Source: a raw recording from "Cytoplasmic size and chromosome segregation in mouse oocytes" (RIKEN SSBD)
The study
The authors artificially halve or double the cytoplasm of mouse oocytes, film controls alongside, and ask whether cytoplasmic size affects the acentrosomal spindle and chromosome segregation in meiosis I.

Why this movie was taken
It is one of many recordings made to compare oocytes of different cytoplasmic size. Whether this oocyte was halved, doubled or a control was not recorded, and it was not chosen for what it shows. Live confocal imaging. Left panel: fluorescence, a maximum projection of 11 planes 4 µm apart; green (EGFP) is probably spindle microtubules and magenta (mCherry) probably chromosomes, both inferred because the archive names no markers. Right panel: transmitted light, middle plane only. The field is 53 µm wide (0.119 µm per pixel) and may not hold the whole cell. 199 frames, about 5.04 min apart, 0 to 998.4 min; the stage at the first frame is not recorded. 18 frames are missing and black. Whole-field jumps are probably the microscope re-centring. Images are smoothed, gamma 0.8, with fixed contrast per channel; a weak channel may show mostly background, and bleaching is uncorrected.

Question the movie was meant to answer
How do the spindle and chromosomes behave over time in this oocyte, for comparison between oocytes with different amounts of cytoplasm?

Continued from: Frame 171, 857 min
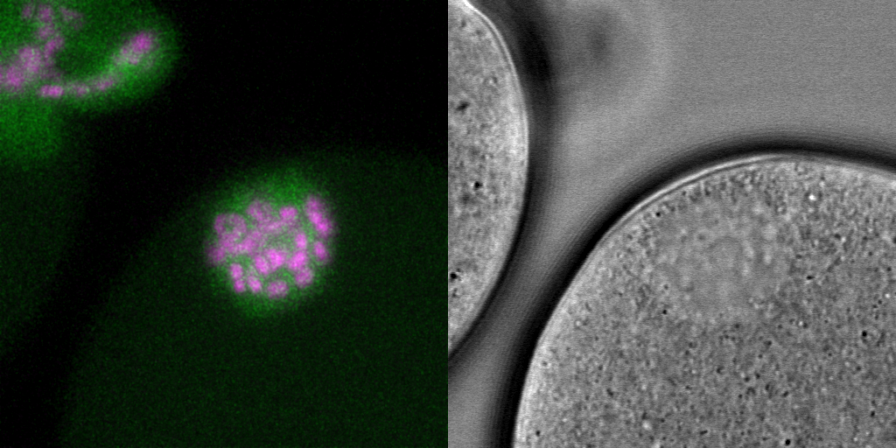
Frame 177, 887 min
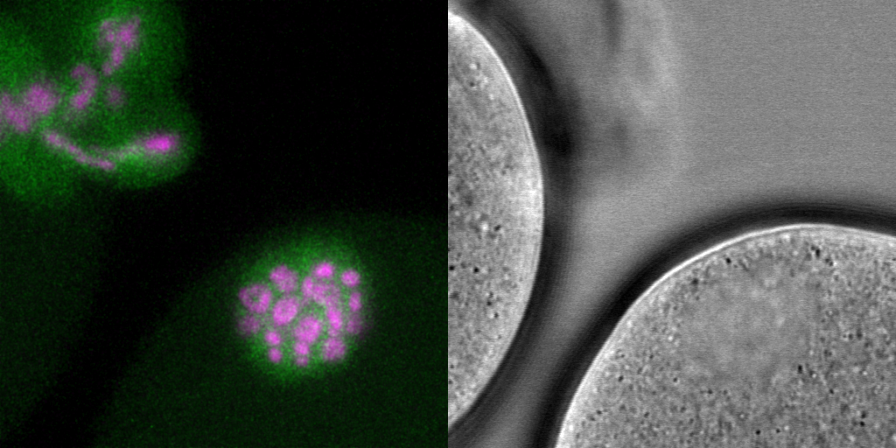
Our oocyte still holds metaphase I, about 13.5 h after envelope breakdown, with bivalents that look like joined homologues. The body at the rim facing the neighbour stays a hollow ring through most of this half hour. At 872 min several rings also come into focus in the transmitted-light plane, independently of the chromosome marker. This strengthens the idea of true loops, probably homologues still held by chiasmata and arm cohesin, which separase has not cut. The microtubules exposed on the cortical side at 857 min are less evident by 867 to 872 min but show again by 882 to 887 min, as rim bodies blur, so the spindle probably rocks in place. The disc stays about 15 µm wide, with no furrow or bulge.

The neighbour's polar-body arc looks smoother by 887 min, so its beading was weak evidence of separate chromosomes. A microtubule-rich strip lies along it. Its retained chromosomes, at the edge of view, border a rounded microtubule lobe that is free of chromosomes, as one half of a meiosis II spindle would appear; the other half is hidden or out of view, so bipolarity is not shown.

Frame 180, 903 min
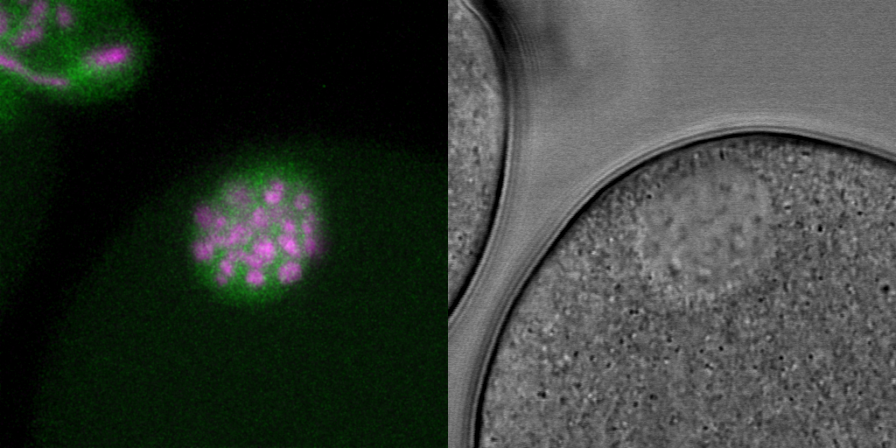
Our oocyte most likely still holds metaphase I, about 13.8 h after envelope breakdown, although its bivalents look different in the last frame. Through 898 min the large bivalent at the rim facing the neighbour is still a clear ring, as expected of arms held by chiasmata. At 903 min that ring and the large inner bodies give way to smaller, fainter, partly overlapping ones.

Spindle tilt or a changed sampling depth probably explains this, because it coincides with a jump of both oocytes across the field. The neighbour's polar-body chromosomes dim at 893 to 898 min and brighten again at 903 min, so depth does vary. Homologues parting along the viewing axis could look similar, but other signs of anaphase are absent: the chromosome disc and the microtubule mass keep their size, the microtubule signal does not rise, chromosome spots still share the organelle-poor spindle area in one plane, and no furrow or bulge appears.

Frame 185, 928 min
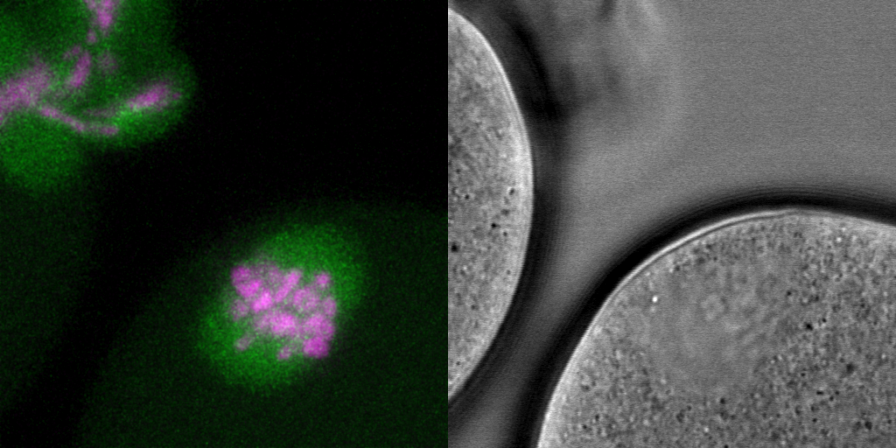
Our oocyte is still in metaphase I, about 14.2 h after envelope breakdown, and its spindle has turned enough to show the bivalents partly from the side. Large, rounded and ring-like bodies are distinct again at 908 to 918 min. From 918 min microtubules emerge on two opposite sides of the chromosomes, and by 928 min they form two broad halves about 22 µm end to end, slightly less than before the pole-on view, as expected if some tilt remains. The bivalents form one thick oblique band between them, roughly 14 by 10 µm, and some bodies lie lengthwise along the axis, as paired homologues under bipolar tension would.

One band without a central gap shows that the homologues have not parted, although very early separation could still hide in projection. Either spindle rotation or rolling of the oocyte could explain the turn, since the two cells also shift relative to each other. No furrow appears.

The neighbour's chromosomes remain condensed, and its retained set still borders a rounded microtubule lobe, with the other half of any meiosis II spindle unresolved.

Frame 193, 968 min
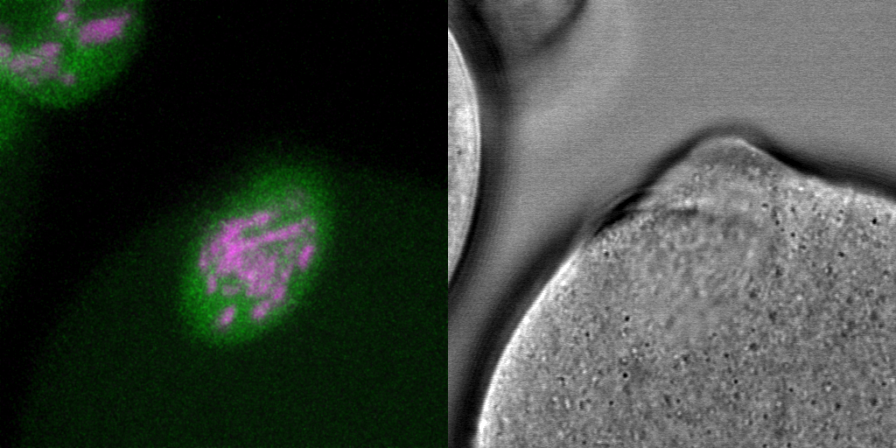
Our oocyte has probably entered anaphase I, about 14.9 h after envelope breakdown. Through 953 min its bivalents stayed as rounded bodies in one oblique band, so the metaphase I hold continued. At 963 min they look more crowded and the cortex beside the spindle starts to lose its smooth curve. By 968 min the rounded bodies have become thin streaks, many lying along the spindle axis, and most of the chromosome signal spreads over about 13 µm, compared with 10 to 11 µm before. Separase has probably cut arm cohesin, letting homologues part with arms stretched behind their kinetochores.

The cortex supports this independently: by 968 min it bulges over the pole facing it and is folded alongside, as expected of actomyosin contraction beginning a polar body. The spindle also lengthens slightly, from about 20 to 22 µm, with its width unchanged near 14 µm, as pole separation would produce. Two cleanly separated sets are not yet visible and the spindle is tilted, so how evenly the chromosomes divide cannot be judged.

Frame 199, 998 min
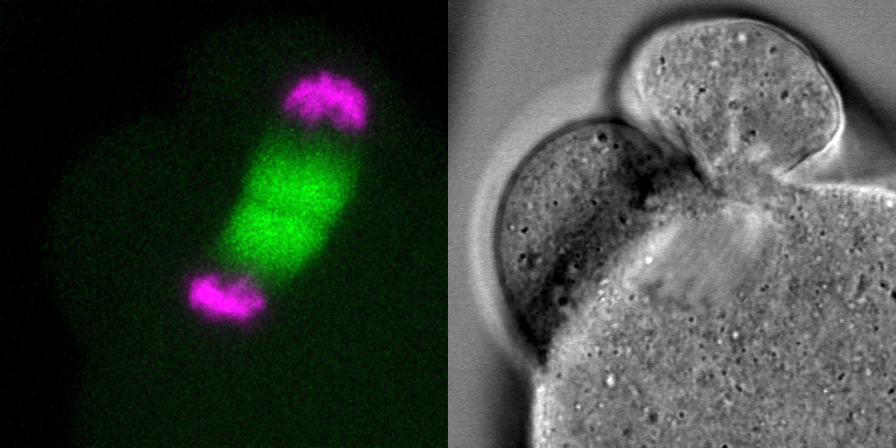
Our oocyte completes its homologue separation and is in early telophase I, confirming the anaphase suspected at 968 min. Its streaks sort into two groups by 978 min, still partly joined, whose centres move from about 13 µm apart to 20 µm at 988 min and 27 µm at 998 min as they compact. Thin strands trail into the midzone at 988 and 993 min, then disappear, so the last arms probably cleared. No laggard remains visible; the two sets carry similar total chromosome signal, but equal segregation cannot be counted.

The microtubule marker roughly doubles between the sets, as expected when falling CDK1 activity favours central-spindle bundling. A dim line at the equator by 998 min probably marks dense antiparallel overlap that admits less marker. The furrow pinches there, and the outer set lies in a rounded polar body on a neck about 10 µm wide; abscission is not shown.

A second, chromosome-free lobe starts to bulge beside the polar body at 978 min and, by 998 min, has swollen next to the retained set to about the size of the polar body or larger. It is possibly a pressure bleb or a cortical response to nearby chromatin. Its fate and the cause of the roughly 15 h wait after envelope breakdown remain unknown.

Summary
Meiosis I must align paired homologues on a spindle built without centrosomes, then expel one set in a small polar body. This oocyte began in prophase I, and its germinal vesicle broke down between 76 and 81 min. The presumed microtubule marker rose around the condensed chromosomes from 96 to 101 min, and a roundish mass became bipolar between about 217 and 257 min. Meanwhile the chromosomes came closer to the cortex, from about 21 µm away at breakdown to 14 µm by 141 min and 10 µm by 534 min, consistent with spindle migration, though rolling may contribute.

Bivalents gathered at the equator, but a narrow plate at 398 min loosened by 408 min, so alignment was still being corrected. From about 469 min the plate was seen nearly pole-on, with about 20 bodies that did not separate for hours. This is a prolonged metaphase I, probably because APC/C stayed restrained, though nothing here measured that. The spindle turned partly side-on by 928 min.

Anaphase I began around 963 to 968 min, about 15 h after breakdown. By 998 min two compact sets lay about 27 µm apart across a pinching furrow. A neighbour had entered anaphase by about 489 to 504 min.

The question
The movie answers partly. It shows the sequence for this oocyte: spindle assembly (96 to 257 min), unstable alignment (398 to 408 min), a long hold (469 to 958 min) and segregation (963 to 998 min). The side-on spindle was about 24 by 17 µm at 257 min and still about 24 µm long at 408 min. No laggard remains visible at 998 min, and the strands at 988 and 993 min cleared, but chromosomes in each set cannot be counted, so accuracy is unknown. Pole-on viewing hides alignment along the axis for about 7.5 h. The volume class is unrecorded, but the curvature of the cell edge around breakdown gives a diameter of about 73 µm, within the usual 70 to 80 µm for mouse oocytes (PMC4728387) and wider than the 57 µm oocyte in recording L19, which has about half the volume. Ours was therefore probably not halved, and probably not doubled, but one oocyte cannot show whether cytoplasmic size matters.

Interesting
First, the neighbour entered anaphase nearly 8 h earlier. Two other recordings also reach anaphase roughly 8 h after breakdown, one of them the small oocyte, whereas a third (L3) has not divided after 15 h, so long holds are not unique to this cell. Persistent checkpoint signalling, weak APC/C activation or a different breakdown time could explain the lag. The lag is certain, its cause open. Imaging Mad2 and securin, with an Mps1 inhibitor added during the hold, would separate the first two.

Second, a chromosome-free lobe swelled beside the retained set from 978 min. Chromatin-derived Ran-GTP may have altered the nearby cortex, or contraction may have forced out a bleb. Another oocyte of similar size (L34) also forms folded cortical lobes during anaphase, and its polar body later becomes rounder, so the lobe here may be transient. The lobe is clear, its mechanism a guess. Imaging actin and myosin II, and perturbing Ran, would test this.

Third, the neighbour's polar body still held condensed chromosomes amid microtubules at 988 min, about 8 h after its anaphase. It may retain enough CDK1 activity to stay M-phase-like. Condensation is fairly certain; activity is speculative. A CDK1 sensor, with higher-resolution tubulin and pole markers, would test whether it builds a spindle.

